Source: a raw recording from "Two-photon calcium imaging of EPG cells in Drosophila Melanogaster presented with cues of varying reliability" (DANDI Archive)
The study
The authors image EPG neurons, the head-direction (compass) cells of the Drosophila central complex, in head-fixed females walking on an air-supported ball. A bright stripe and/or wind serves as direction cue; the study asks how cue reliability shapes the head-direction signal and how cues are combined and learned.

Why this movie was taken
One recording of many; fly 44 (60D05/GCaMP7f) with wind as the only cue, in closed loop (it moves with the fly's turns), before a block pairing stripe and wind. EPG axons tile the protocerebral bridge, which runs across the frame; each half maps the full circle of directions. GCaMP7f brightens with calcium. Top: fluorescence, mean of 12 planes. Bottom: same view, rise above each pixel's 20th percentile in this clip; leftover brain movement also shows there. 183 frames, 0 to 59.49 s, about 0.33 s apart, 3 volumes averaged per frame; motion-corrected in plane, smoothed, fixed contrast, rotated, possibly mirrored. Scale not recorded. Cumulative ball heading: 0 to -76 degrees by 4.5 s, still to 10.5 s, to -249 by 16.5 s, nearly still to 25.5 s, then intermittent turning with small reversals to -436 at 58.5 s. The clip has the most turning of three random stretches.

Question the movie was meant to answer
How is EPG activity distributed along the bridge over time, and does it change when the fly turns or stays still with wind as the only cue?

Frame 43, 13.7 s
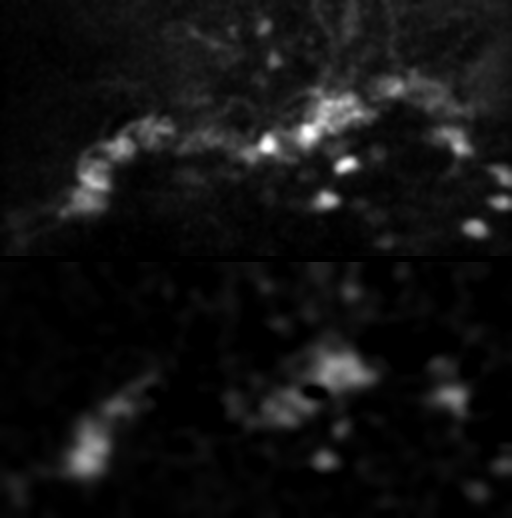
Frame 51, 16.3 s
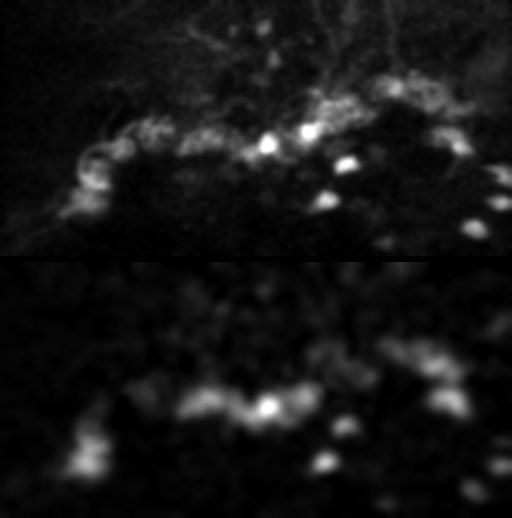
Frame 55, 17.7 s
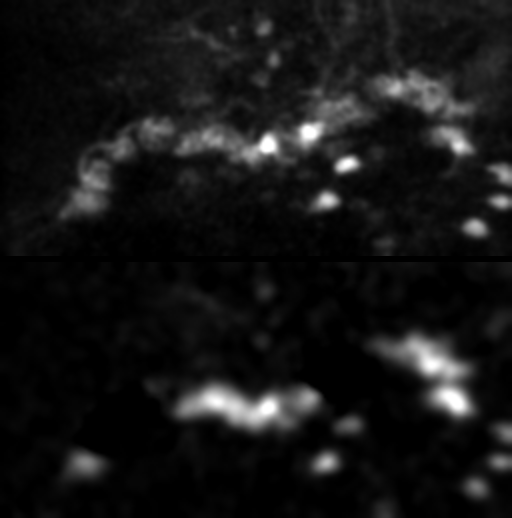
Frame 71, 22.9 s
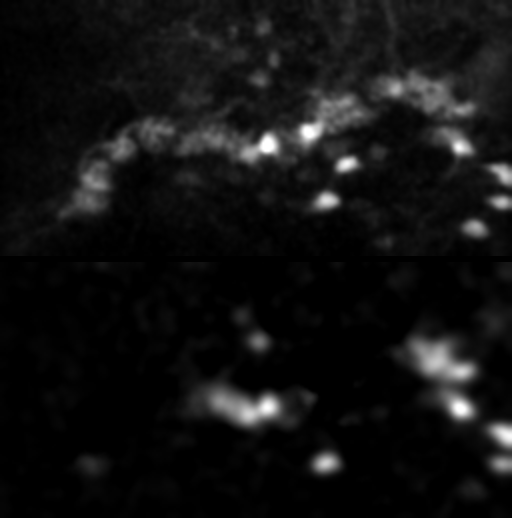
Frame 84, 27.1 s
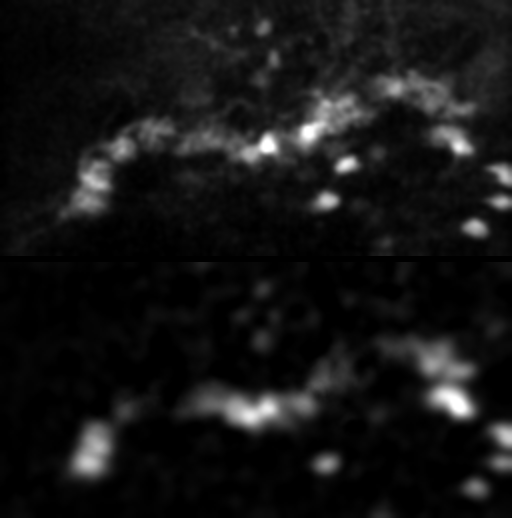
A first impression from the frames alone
The strongest and sharpest bump forms after the fly stops turning. Seen: both copies keep brightening and tightening from 17.0 to about 20.3 s although the turn ended near 16.5 s, and the bump is still clear at 25.5 s. It is among the brightest bridge activity in the clip. After the 4.5 s stop the bump vanished within a few seconds. Established: bump amplitude tends to rise with rotational speed in other work. Inference: something other than turning speed sets gain here, such as forward walking without turning, arousal, recent turn size, or how well this heading matches the wind input. Different baseline fluorescence among glomeruli could contribute.

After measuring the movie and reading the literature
Compass signal gathers into one clear bump after turning
In one of two pauses by one fly, its compass signal gathered from a spread-out pattern into the clearest bump of this one-minute clip within about two to three seconds of the end of a turn, with no rise in total signal, and then faded; the cause is unknown and other pauses did not clearly repeat it.

The broad claim fails first: a bump that builds to its clip maximum after a turn ends was seen in 1 of 2 stops here and in 0 of 6 post-turn stops in other movies. What follows concerns one event in one fly.

A compass bump should keep its place when turning stops, and often weakens. At the second stop (16.5-25.5 s), inner-left and outer-right glomeruli rose for about 1.8 s, held until about 22 s, then declined. Fitted depth was the largest of the clip under raw, dF/F and range-normalised scaling, with every baseline tried, including one leaving this stop out, and compared with the same glomeruli in other epochs. Strength is therefore confirmed, although the bottom panel exaggerates it and two dim bins add to it.

The bump was not the sharpest: its width matched later bumps in dF/F and was greater in raw units. Nor did the bridge brighten. Depth more than doubled from the first second of the stop while mean signal stayed at 0.38 to 0.37, as previously active glomeruli emptied. The first stop is a weak contrast, because its bump was shallow from the start.

I first read this as a bump finishing its journey, blurred by calcium lag. A simulated constant-depth bump, swept along the recorded heading with the same frame averaging and a decay constant, contradicts that. Lag of about 1 s explains the remaining phase shift, but leaves 0.86 of the depth before the stop; the observed fraction was 0.32, and no decay constant tried gave less than 0.64. So condensation of a broad pattern is the better description, assuming the supplied heading is correctly timed. Averaging over planes could still hide depth movement, and the excerpt contains only two long stops.

The cause is untested. Forward speed, leg movement and wind position were not supplied, and brain motion failed as a stand-in for walking. Recent turning is possible, but large turns in flies 30 and 47 were followed by ratios of only 0.95-1.25. Fly 33 rose 1.22-fold to near its maximum during near-stillness, a partial case with no recorded turn before it. Turning speed correlated with depth in flies 30 and 47 but not in this fly.

PMC9729112, the nearest paper opened, links EPG amplitude to rotational speed and dopamine. The source paper notes stable bump position at rest and excludes immobility from its accuracy measure. What remains is a single exception to the speed rule: real in amplitude, unexplained, and not shown to recur.

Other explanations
The rivals are possible causes and may coexist.
1. Forward walking without turning, leg movement or arousal (about 35%). For: slower decay than stop 1; bridge steps up near movement onsets. Against: no measurement supports it. My brain-motion stand-in did not separate moving from still in any movie, so its null is uninformative.
2. Recent turning, for example dopamine-linked gain (about 20%). For: larger preceding turn (107 against 22 deg in 3 s); PMC9729112. Against: stops after large turns in fly 30 (187 deg) and fly 47 (95 and 110 deg) have build-up ratios of only 0.95, 1.25 and 1.0.
3. This heading or its match to the wind (about 20%). For: these glomeruli are brightest here. Against: at 26.5-34 s, near this heading, depth is only 0.067 (p10 baseline; 0.128 with stop 2 left out). Wind position unavailable.
4. Calcium lag or averaging alone (about 10%). For: explains the residual phase shift. Against: the blur model. An error in heading timing is untested.
5. Baseline or display alone (about 5-10%). For: it inflates the panel, and low-F0 bins inflate dF/F. Against: ranking kept under every baseline and within glomeruli.
6. Depth movement or saturation (about 5-10%). For: untested depth motion, clipped pixels in four bins. Against: clipped pixels removed for fits; both copies rise together.

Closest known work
Nearest: PMC9729112 (opened). Same: EPG jGCaMP7f bump amplitude correlates with rotational speed, and ExR2 activation transiently raises it. Differs: visual cue and averages over speed; no post-stop time course in the passages read. What is left: one event in which the deepest bump of a clip came after a turn, with the bridge mean flat.
PMC5440168 (opened). Same: EPG amplitude, but not half-width, varies with angular velocity; control-fly amplitudes rose when flies were more active at 31 C. Differs: no post-stop analysis seen.
PMC12321575 (opened), source paper. Same: stable bump position at rest; amplitude and width vary with cue. Differs: no pause dynamics seen.
PMC10881393, PMC10881397 (opened): standing periods excluded from several analyses; no EPG post-stop amplitude seen.
PMC4704792: not open; my memory of persistence in standing flies is only a lead.

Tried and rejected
- Pure lag or blur as the cause, which was my first explanation: rejected by the sweep model within its assumptions (observed ratio 0.32; model never below 0.64).
- Display or baseline scaling alone: rejected.
- 'Sharpest': rejected.
- Rise in total activity: rejected.
- General post-stop build-up: not supported; ratios in the 8 other stops are 0.95-1.25.
- Brain motion as a stand-in for walking: failed its own control (first attempt crashed).
- Turning speed as the driver: correlation with amplitude is -0.14 here and -0.08 in the same fly with stripe, but 0.63 in fly 30 and 0.43 in fly 47, so a speed link exists in some clips and counts against a general claim.
- Caveats: hand-drawn bridge bins, baselines from 60 s clips rather than trials, approximate two-cycle fits (poor in much of this clip), heading sampled every 1.5 s.

